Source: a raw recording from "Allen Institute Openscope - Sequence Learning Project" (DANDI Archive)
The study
Head-fixed mice on a running wheel passively watch three 2 s natural movie clips (A, B, C) while a multi-plane two-photon microscope images four visual cortical areas at two depths each. Random-order sessions come before and after training sessions, in which A-B-C repeats for 50 min, followed by 20 min of random order. The project asks whether cortical neurons come to predict a learned sequence, and whether this is common to several areas.

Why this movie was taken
It is one routine excerpt of many, not chosen for what it shows. Awake female mouse 687158 (128 days, Cux2-CreERT2;Camk2a-tTA;Ai93) is 26 min into a training session, with one earlier one on record; repeats 262-272 of 500. Lateromedial visual cortex (LM), 176 µm deep. GCaMP6f in upper-layer excitatory neurons brightens when a cell fires. Left: fluorescence. Right: dF/F against each pixel's median in this clip, 0 to +48%; dips below baseline are black, and flickering speckle is noise. 142 frames over 59.32 s, about 0.42 s each (4 raw frames averaged), smoothed, motion-corrected by the authors; 1.19 µm pixels. Clips run back to back: A from -1.2 s, B 0.8 s, C 2.8 s, then every 6 s. Recorded running speed is 0 throughout.

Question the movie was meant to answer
Which cells change in brightness, when, and does any activity relate to the clip sequence?

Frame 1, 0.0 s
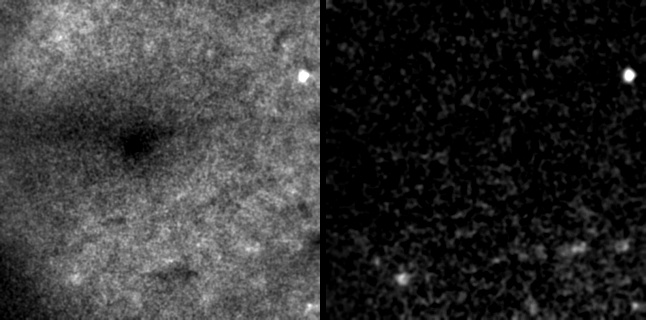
The excitatory neurons here lie in the upper layers of LM, a higher visual area that receives strong input from primary visual cortex and, in other work, responds to patterned and moving images. When one spikes, calcium enters through voltage-gated channels and binds GCaMP6f. Its fluorescence rises within tens to hundreds of milliseconds and decays more slowly, so each brightening is a smeared report of recent firing. Upper-layer cells usually fire sparsely because local inhibition restrains them. The experiment asks whether repeated A-B-C makes some cells fire at set points in the sequence, or ahead of an expected clip. A cell locked to it should return every 6 s, whereas spontaneous or arousal-linked firing need not.

The mouse is stationary and 1.2 s into clip A, and the network is mostly quiet. One compact cell near a side edge of the field is far above its own median, saturating the dF/F scale, so it has probably just fired a burst. A second cell, far across the tissue, is moderately raised, and a few fainter patches low in the field suggest weaker activity or out-of-focus neuropil. The dark central hollow and its band are probably a blood vessel and its shadow, which lack indicator. One frame cannot tie any of this to clip A.

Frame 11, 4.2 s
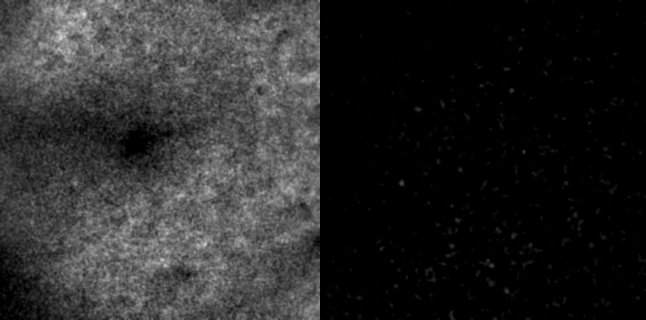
The upper-layer network fires in brief, scattered events and returns to quiet after each. The neuron that was saturated during clip A keeps only a weak remnant at 0.4 s and is near its median by 0.8 s. In other mice GCaMP6f halves in roughly 0.14 to 0.35 s after firing [PMC4177405], so its burst had probably ended by about the first frame. A different compact source, nearer the field's upper edge, is strongly raised at 2.1 s, past the middle of clip B, with a weaker patch elsewhere. A patch low in the field rises at 2.5 s and is joined by other modest ones at 2.9 s; all are gone by 3.4 s. The first of these rises precedes C, so C cannot have started it, and late B drive or spontaneous firing is likelier. A mid-field cell is also weakly raised at 2.5 s, about 17% above its surroundings.

By 4.2 s, well into C, no cell stands clear of the speckle. Different cells thus took turns, but one pass cannot separate clip drive from spontaneous firing; returns 6 s later would.

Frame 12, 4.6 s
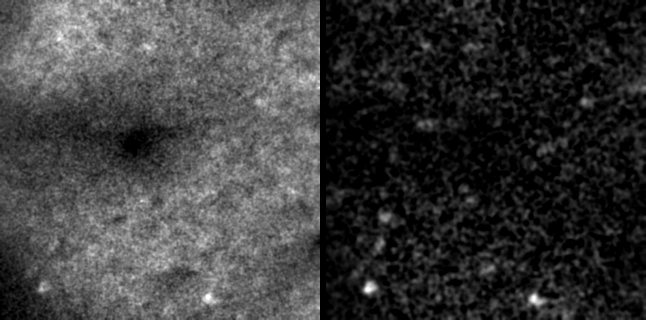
Several excitatory neurons appear active near the end of clip C, most clearly two compact cells far apart along the field's lower edge. Both are also bright in the fluorescence itself, which fits calcium entry from recent bursts. Weaker soma-sized patches rise elsewhere. Clip A begins about 0.2 s later, so an ordinary visual response to it is unlikely. Late C drive, spontaneous firing, an arousal-related event or anticipation of A all remain possible, and a return near 10.6 s would favour sequence locking.

The whole tissue also moves from mostly below baseline to a faint, field-wide rise within one frame. The tissue does not shift sideways and its fine structure looks much as before, so a large brain movement is unlikely. Many fine axons and dendrites in the neuropil probably brightened together, from shared visual input or arousal, although a slight change of focus cannot be excluded. Zero wheel speed does not rule out an arousal change or a small postural twitch.

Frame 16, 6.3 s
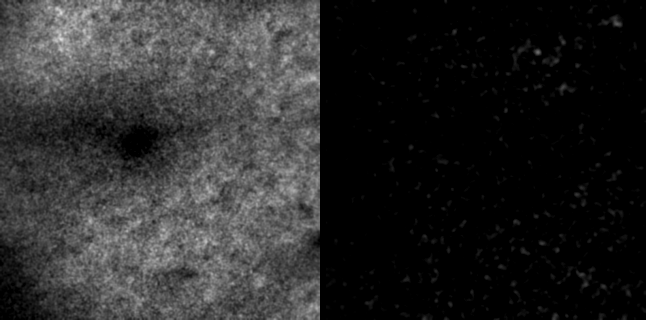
As clip A follows C, the excitatory neurons keep taking turns rather than firing as one group. Of the two cells bright late in C, one is only faint at 5.0 s and the other is no longer distinct, so their bursts were brief. The strongest new response at 5.0 s is a cell at the field's upper edge, 0.2 s into A. Four neighbouring soma-sized patches also stand out. One was already weakly raised at 4.6 s, before A began, so A cannot have started its rise. The others could reflect early A or late C. One persists to 5.5 s, plausibly through slow calcium clearance or further spikes.

Different scattered cells are raised at 5.9 s, and the strongest is lost by 6.3 s. At this same phase of A, no cell near a side edge matches the first frame's saturated one, which weakens sequence locking for that cell.

The whole tissue dims at 5.5 s, recovers, then dims further at 6.3 s, without sideways shift or clear loss of fine structure. A shared fall in neuropil activity is therefore likelier than a focus change.

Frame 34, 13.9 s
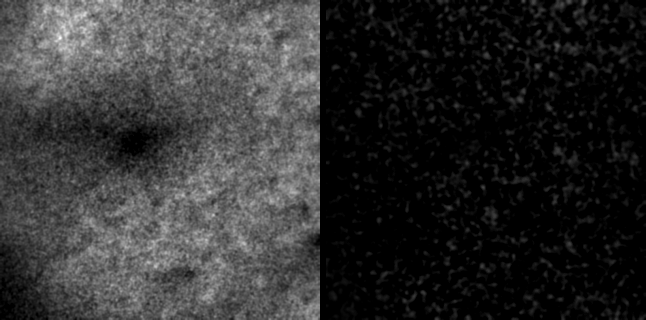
Isolated excitatory neurons fire briefly again, without a population-wide burst. At 8.8 s, as B gives way to C, one cell near the field's side edge and another near its lower edge are modestly raised, the second since 8.4 s. Any spikes behind these rises came before C could drive them, so late B drive, spontaneous firing or anticipation of C remain possible. A stronger response follows at 9.3 s, 0.5 s into C, in a side-edge cell next to, but separate from, the first frame's saturated one. All are indistinct by 10.1 s, consistent with calcium clearance.

At 10.9 s, 0.1 s into A, a cell at the upper edge rises where one rose at 5.0 s, a first hint of firing locked to A's onset. Others near that edge are up at 11.4 s. The low side-edge cell of 8.8 s is faintly raised again at 12.6 s, 3.8 s later and at a different phase, which argues against strict sequence locking for it. Another cell peaks alone at 13.0 s, 0.2 s into B.

By 13.9 s, mid-B, no cell matches the strong upper-edge response of 2.1 s, two cycles earlier, which weakens the case for a reliable B response. The tissue's faint, diffuse rise here probably reflects neuropil.

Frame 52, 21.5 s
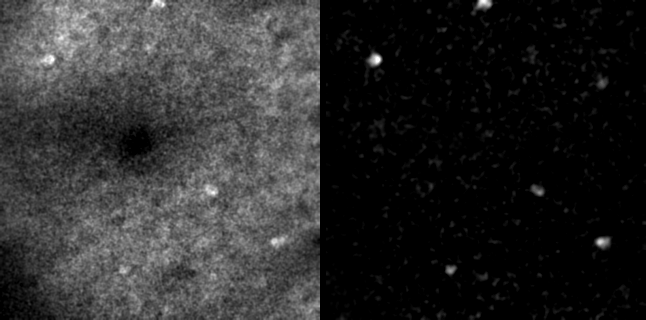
Three excitatory neurons now fire together as B gives way to C, the best hint of sequence locking so far. At 20.6 s, about 0.2 s before C, a mid-field cell saturates dF/F, a cell near the lower edge is clearly raised and one low near the side edge begins to rise. All three are saturated at 21.0 s and fading by 21.5 s as calcium is cleared. One pass earlier the side-edge cell rose at 14.7 s and peaked at 15.1 s, while the mid-field cell was weakly raised at 14.7 s, as at 2.5 s, though not near 8.6 s. These rises begin about when B ends, so C is unlikely to start them, although each frame averages 0.42 s. Late B drive and anticipation of C both remain possible. Other cells, high in the field, join only after C's onset.

Elsewhere neurons still take turns. An upper-edge cell is bright at 16.8 and 17.2 s, as A begins, where one rose at 5.0 and 10.9 s. Another saturates at 17.7 s, 0.9 s into A, and is faint 0.4 s later. A low cell raised at 18.1 s occupies the place of the first frame's second cell, at the same late phase of A. The tissue then dims diffusely, probably as neuropil activity falls.

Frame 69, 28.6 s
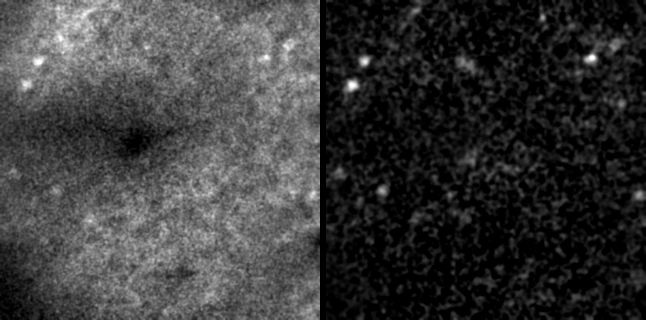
Two sets of excitatory neurons now repeat at the same points in successive sequences. The mid-field cell of the B-to-C transition is faint at 26.5 s, saturated at 26.9 s, 0.1 s into C, and fades by 27.8 s. It follows its 20.6 s burst by about one sequence, which strengthens its locking. Its lower-edge and side-edge companions do not return, so the group is not fixed.

Near the end of C, one cell high in the field saturates dF/F from 22.3 s; by 22.7 s two neighbours and a distant cell across the tissue also rise. All four return in the same places at 28.6 s, some only faintly. Both moments precede A's onset, so late C content or anticipation of A could drive them; random order would help separate these. The whole tissue is diffusely raised both times, but also at 24.0 and 26.1 s, when most of the set is missing, so focus alone is a poor explanation.

Another neuron, high near the opposite side edge, is bright from 26.1 to 28.6 s with a one-frame lapse at 26.9 s, so it probably fired several times across late B and C. A close neighbour of the first late-C cell saturates mid-A at 24.0 s.

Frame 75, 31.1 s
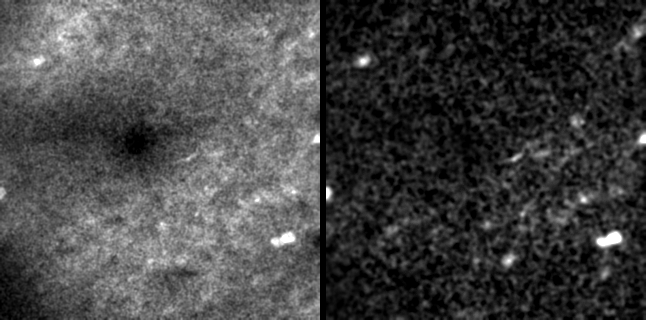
The excitatory neurons pass from a late-C group, through a lull during A, into a stronger rise as A gives way to B. Most cells active at 28.6 s fade by 29.0 s; one high near the field's side edge lasts until then and is near baseline by 29.4 s. It is bright again at 30.7 s, late in A, probably from new spikes, so its firing is not confined to late C. In the lull, a weak soma-sized patch low in the field rises at 29.9 s, 1.1 s into A, where it also rose at 17.7 and 24.0 s.

A cell at that same edge and a faint soma-sized patch across the field also rise at 30.7 s, before B, so B cannot have started them. The patch is the low side-edge cell that fired around C's onset at 15.1 and 21.0 s, so its firing is not confined to that phase. By 31.1 s, 0.3 s into B, it and an adjoining cell saturate dF/F, and a cell at the nearby edge is very bright. These later rises could reflect early B, late A or spontaneous firing.

Thin processes, probably neurites, appear with them while the whole tissue brightens in place. Calcium entry into many processes at once could explain both, though a slight focus change cannot be excluded.

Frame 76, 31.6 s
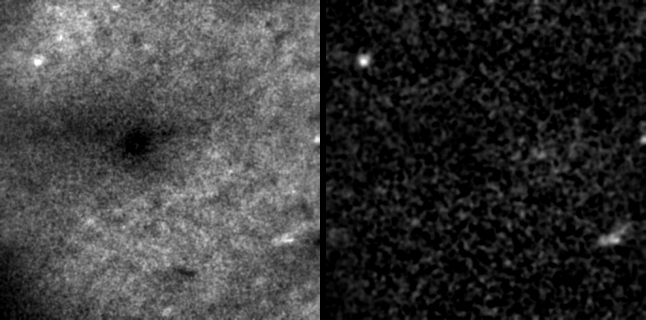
The burst as A gave way to B was short-lived: by 0.8 s into B most of the excitatory neurons raised at 31.1 s have fallen back. The adjoining pair drops from saturation to a moderate rise, and the cell at the nearby edge dims. Both are consistent with spiking having slowed or stopped while calcium is cleared, so sustained firing through B looks unlikely for them. The cell at the opposite edge is gone, and the tissue has not shifted sideways, so its signal itself probably fell.

The high cell near that edge behaves differently. It stays bright from 30.7 s, in late A, into mid-B, longer than one brief burst would readily explain, so it probably kept spiking across the clip change.

The thin processes vanish as the whole tissue dims, which fits a shared drop in neuropil calcium after the burst. The fading pair takes on an oblique, streaked outline, perhaps because neighbouring processes now stand out beside the dimmer somata; a slight focus change could add to this, although the high cell's persistence shows that focus was not lost everywhere.

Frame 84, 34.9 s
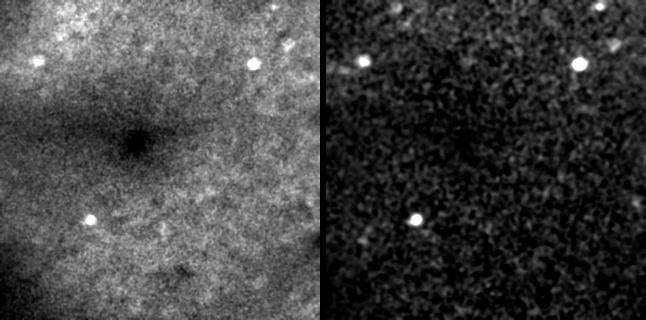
The mid-field excitatory neuron fires around C's onset for a third successive pass, which makes its locking to the sequence stronger. It saturates dF/F at 32.8 s and fades by 33.7 s; because the frame averages 0.42 s around the clip change, late B drive, anticipation and the very start of C cannot be fully separated here. The low side-edge cell, a companion at 21.0 s, also rises at 32.8 and 33.2 s, and the lower-edge one faintly at 32.8 s, so part of that group is back.

A low-field cell instead climbs from 33.2 s to saturation by 34.1 s and stays there, implying continued spiking rather than one burst.

At 34.9 s, as A begins, a cell high in the field saturates. It lies about 14 µm from the one that saturated late in C at 22.7 s, which stays at baseline, and the distant cell of that group is also quiet. Only one neighbour is shared, so the late-C group does not return on this pass. The high side-edge cell also brightens, but it has fired in B and C too. The tissue is diffusely raised, probably through neuropil.

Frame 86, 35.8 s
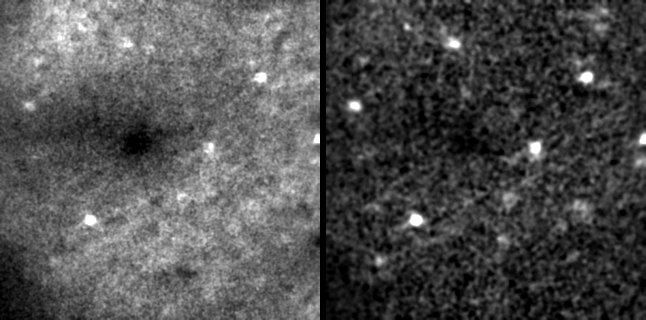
About 1 s into clip A, the excitatory neurons hand over from the group raised at the C-to-A boundary to a largely different set. The cells high in the field and near the side edge dim at 35.3 s, as expected if spiking has slowed and calcium is being cleared. By 35.8 s the first is near baseline and the second much weaker. A close neighbour of the first is then bright, along with another side-edge cell, one high in the field, one mid-field and one at the opposite edge. The low-field cell has not moved, so a lateral image shift does not explain the swap.

Most of these newcomers were indistinct 0.5 s into A, so if A drives them, a later feature of the clip is more likely than its onset. The close neighbour also saturated 1.2 s into A at 24.0 s, and a weak patch low in the field has risen about 1 s into each A since 17.7 s. The low-field cell dims and then saturates again, probably through renewed spiking, so its activity spans late C and A. Cells near the upper edge peak only briefly at 35.3 s. The tissue brightens diffusely to its highest level yet, probably because many neuropil processes are active too. Returns near 41.8 s would test locking.

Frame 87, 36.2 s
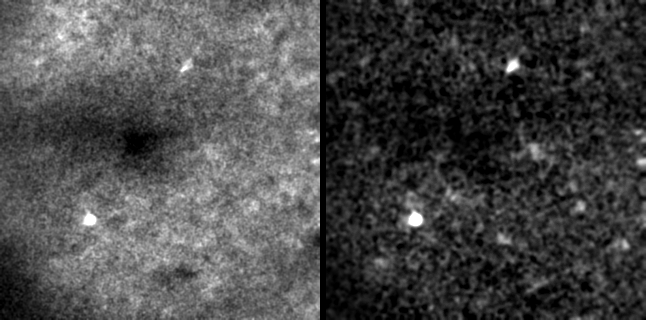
The group of excitatory neurons raised 1 s into A is brief: by 36.2 s, 1.4 s into A, most have fallen to or near baseline and one different neuron, high in the field, saturates dF/F. The mid-field cell keeps a clear remnant, as expected if spiking has stopped and calcium is being cleared. Other bright cells lose most of their signal within 0.4 s, which fits GCaMP6f: in other mice its half-decay is roughly 0.14 to 0.35 s [PMC4177405]. Clearance after short bursts can therefore explain the handover without motion. The new cell looks oblique, perhaps because a process is lit beside its soma, and its compact rise favours real firing.

The low-field neuron stays saturated in place, arguing against a large lateral shift. It has now been raised for about 3 s, from early C through most of A, which implies repeated spiking unrelated to any single clip. The newcomer's rise precedes B by 0.6 s, so B cannot have evoked it; late A drive, spontaneous firing and anticipation remain possible.

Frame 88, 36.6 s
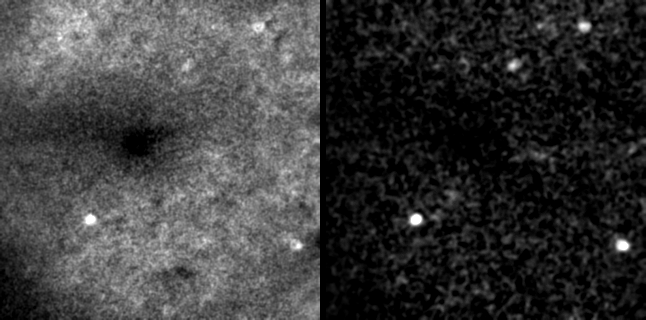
Late in A, about 0.2 s before B, activity passes to a few separate excitatory neurons while the rest of the network looks quiet. A neuron low near the field's side edge goes from a faint patch to saturation, probably a fresh burst, and one high toward the same edge rises clearly. Both brighten in the raw fluorescence while the tissue dims, so a field-wide brightness shift cannot explain them. B has not begun, so late A drive, spontaneous firing or anticipation remain possible. The cells that rose at this phase one pass earlier, at 30.7 s, were in other places, so nothing here suggests locking yet.

The previous newcomer falls to a moderate signal in place, as expected when spiking slows. The low-field neuron remains saturated, so it probably keeps spiking to the end of A. The diffuse dimming late in A resembles that at 6.3 and 18.5 s, so neuropil activity may itself follow the clip.

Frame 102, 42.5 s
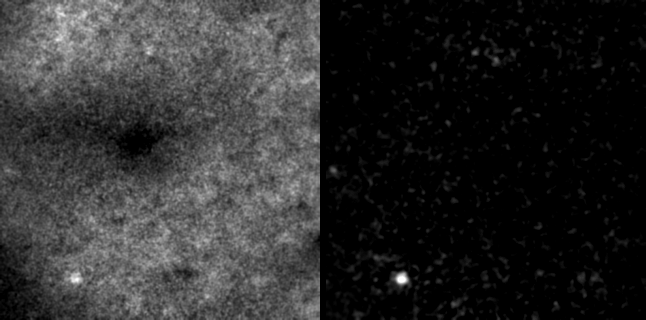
Clip C recruits recurring excitatory neurons at its start and at its end. The mid-field neuron saturates dF/F at 38.7 s, just before C, and 39.1 s, then fades and is gone by 40.4 s. This is its fourth successive strong return, so late B drive or anticipation of C remains likely. The lower-edge companion rises with it, and two cells on opposite sides high in the field follow at 39.1 to 39.5 s, as around 21.0 to 21.5 s. The low-field neuron, quiet by 37.9 s, fires again in place at 40.0 and 40.4 s, and a side-edge cell climbs to saturation with it. Both also fired late in C at 28.2 s. The distant cell of the earlier late-C group is up at 40.8 s.

At 41.7 s, 0.8 s into A, the 35.8 s group partly returns: the opposite-edge cell strongly, two high cells and the low patch more weakly. The low-field neuron's sustained firing through A does not repeat. A low cell then fires at 42.1 and 42.5 s, where one was raised late in A at 0.0 and 18.1 s. The pair bright at 36.6 s is missing. The tissue is dim again late in A, probably from reduced neuropil activity.

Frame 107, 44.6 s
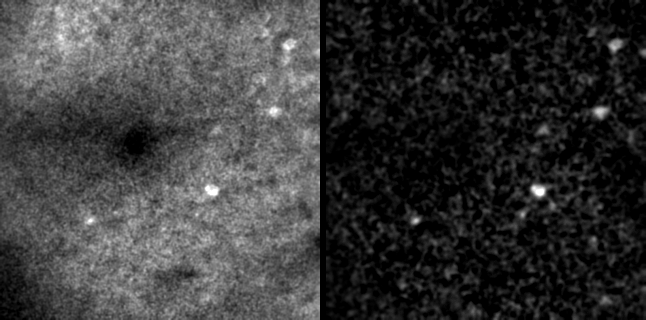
Activity builds through clip B from near silence to several excitatory neurons firing just before C. The low cell that fired late in A is faint by 42.9 s and gone by 43.3 s, so it did not sustain firing into B. B's onset at 42.8 s recruits no clear group: weak patches near the upper edge soon fade. At 43.8 s, 0.9 s into B, a small elongated source, possibly a process, is faintly raised where it was at 25.7 and 37.9 s, a tentative hint of B tuning. One neuron above mid-field then peaks at 44.2 s and leaves a faint remnant 0.4 s later, consistent with a short burst and calcium clearance.

At 44.6 s the mid-field neuron, indistinct at 44.2 s, saturates dF/F, with two cells high toward the side edge and, more weakly, the low-field neuron across the tissue. C is still about 0.3 s away, so it is unlikely to have started these rises. This fifth successive strong return, in the same place, strengthens locking to the B-to-C transition, whether through late B drive or anticipation. The tissue also lifts diffusely, but the cells' compact brightening in the raw fluorescence, without any shift, favours firing.

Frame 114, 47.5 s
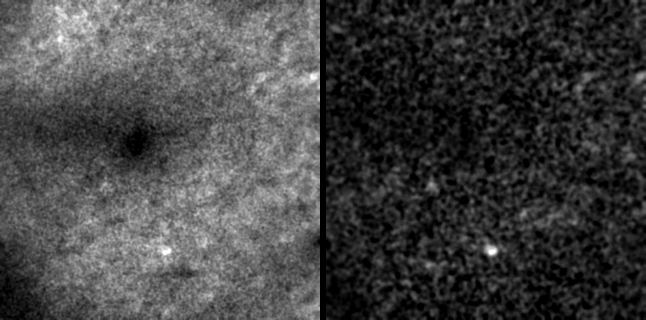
The mid-field excitatory neuron's burst runs across the B-to-C transition. Already saturated before C, it brightens further in the raw fluorescence at 45.0 s, 0.2 s into C, while the surrounding tissue dims, so more spikes probably followed. A small process lit nearby at 45.4 s may be a dendrite. The cell fades by 45.9 s and is gone by 46.3 s, as calcium is cleared. Early C could have added to a response that began in late B.

Its lower-edge companion rises strongly at 45.0 s, as at 21.0 and 38.7 s, and the two cells on opposite sides high in the field reappear weakly at 45.0 to 45.4 s. Some neurons thus recur around this transition, although their strength varies.

Most of C is then nearly silent, and the low-field neuron does not repeat its late-C firing. At 46.7 s, just before A, the high cell that saturated late in C at 22.7 and 28.6 s is bright again in the same place, and the distant cell of that group is faintly raised. The two neighbours are missing, so locking belongs to individual cells rather than to a fixed set. A different low cell fires 0.7 s into A.

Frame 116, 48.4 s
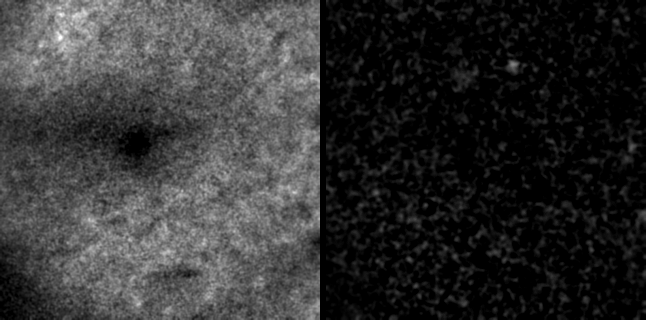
The excitatory neurons quiet down through the second half of clip A. The low cell that fired 0.7 s into A drops to a moderate remnant in place at 48.0 s and is gone by 48.4 s, as expected if its burst was brief and calcium was then cleared. Around 1.2 s into A, only a weakly raised cell at the side edge, a small spot that may be a neurite and a few faint patches appear. The edge cell leaves a trace 0.4 s later. The strong 35.8 s group does not return as a set, so its locking to A is at best partial; but the weak patch low in the field has now risen about 1 s into six successive A clips.

By 48.4 s, one cell high in the field rises moderately beside a fainter patch. B is still 0.4 s away, so it cannot have driven them. It lies where a cell fired late in A at 36.2 s, so a return at this phase is possible, though intervening passes lacked it. The whole tissue dims, as it did late in A at 36.6 and 42.5 s, without shifting or losing fine structure. A sequence-linked fall in neuropil activity is therefore likelier than depth motion.

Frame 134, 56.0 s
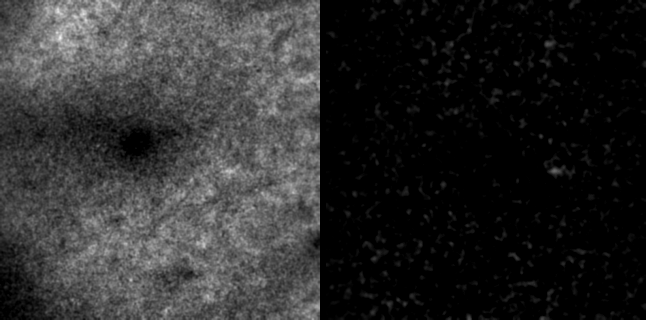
The mid-field excitatory neuron fires at the B-to-C transition again, making its locking the best supported in this clip. At 50.9 s it saturates dF/F and is very bright in the raw fluorescence, about 6 s after its last burst. C is only just starting, so late B drive or anticipation is likelier than C itself. It is weaker at 51.3 s and near baseline by 51.7 s, as calcium is cleared. The two cells on opposite sides high in the field follow at 51.3 s, as on earlier passes.

Late in C, at 52.6 s, the side-edge cell that fired at 28.2 and 40.4 s is bright again, with the distant cell and, faintly, the high cell of the late-C group. Their repeated return before A supports locking, to late C content or to anticipation of A.

In B, the small elongated source toward the side edge is up at 49.6 s and again at 55.5 to 56.0 s, adding to its rises at 25.7, 37.9 and 43.8 s and strengthening the hint of B tuning.

At 53.4 s, 0.6 s into A, a different neuron saturates and appears as a ring, as expected when GCaMP6f stays out of the nucleus. Upper-edge cells accompany it. By 54.7 s nearly all are silent as calcium is cleared.

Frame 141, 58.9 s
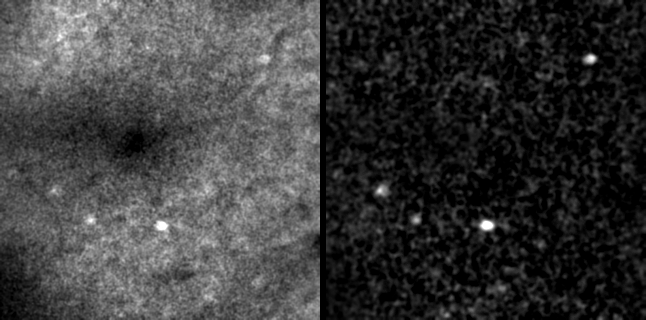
The mid-field excitatory neuron fires at the B-to-C transition yet again. Near baseline at 56.4 s, it saturates dF/F at 56.8 s, as C begins, probably too early for C to have driven the rise, although the frame averages 0.42 s. It fades by 57.2 s as calcium is cleared, with a short process, probably a proximal dendrite, still faintly lit beside it. It has now fired strongly in the same place on seven successive passes since 20.6 s, making chance very unlikely. Fixed-order clips cannot separate late B drive from anticipation of C.

Late in C, the low-field neuron saturates at 58.1 and 58.5 s, in the same place as at 34.5 and 40.4 s, so it is phase-matched but unreliable. The side-edge cell joins at 58.5 s, as it did late in C at 28.2, 40.4 and 52.6 s.

By 58.9 s both have dropped quickly while three other cells rise as A begins, too early for A to drive them. Two of the three are the high cell and the distant cell that fired near this point at 22.7 and 28.6 s, so individual late-C cells are recurring. The tissue has not shifted, and calcium clearance can explain the handover.

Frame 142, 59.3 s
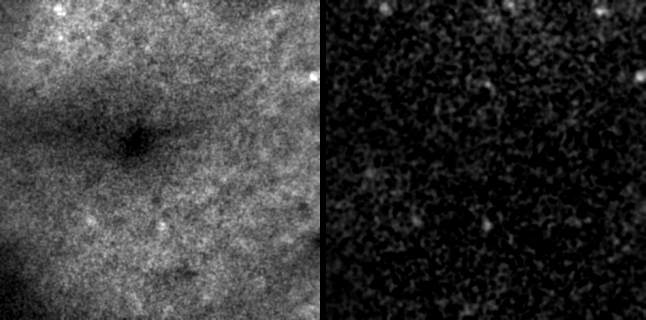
Half a second into clip A, activity passes from the neurons raised at the C-to-A boundary to a different, weaker set. The strongest low cell drops from saturation to a moderate signal in place, and a neighbour leaves a faint trace, consistent with bursts having ended and calcium being cleared. The cell high toward the side edge is also lost within one frame, as other briefly active cells have been in this clip. The remnants have not moved, so a lateral shift does not explain the swap.

A side-edge cell and a few upper-edge patches are newly up, the first and one of the patches also bright in raw fluorescence. Early A could have driven these, unlike the 58.9 s group. The side-edge cell also fired early in C at 9.3 s, so it is not selective for A. Two of the patches lie where cells rose 0.5 to 0.6 s into A at 35.3 and 11.4 s respectively, but most passes lacked them, so evidence for A tuning there is weak. The B-to-C mid-field neuron remains the best-supported locking here.

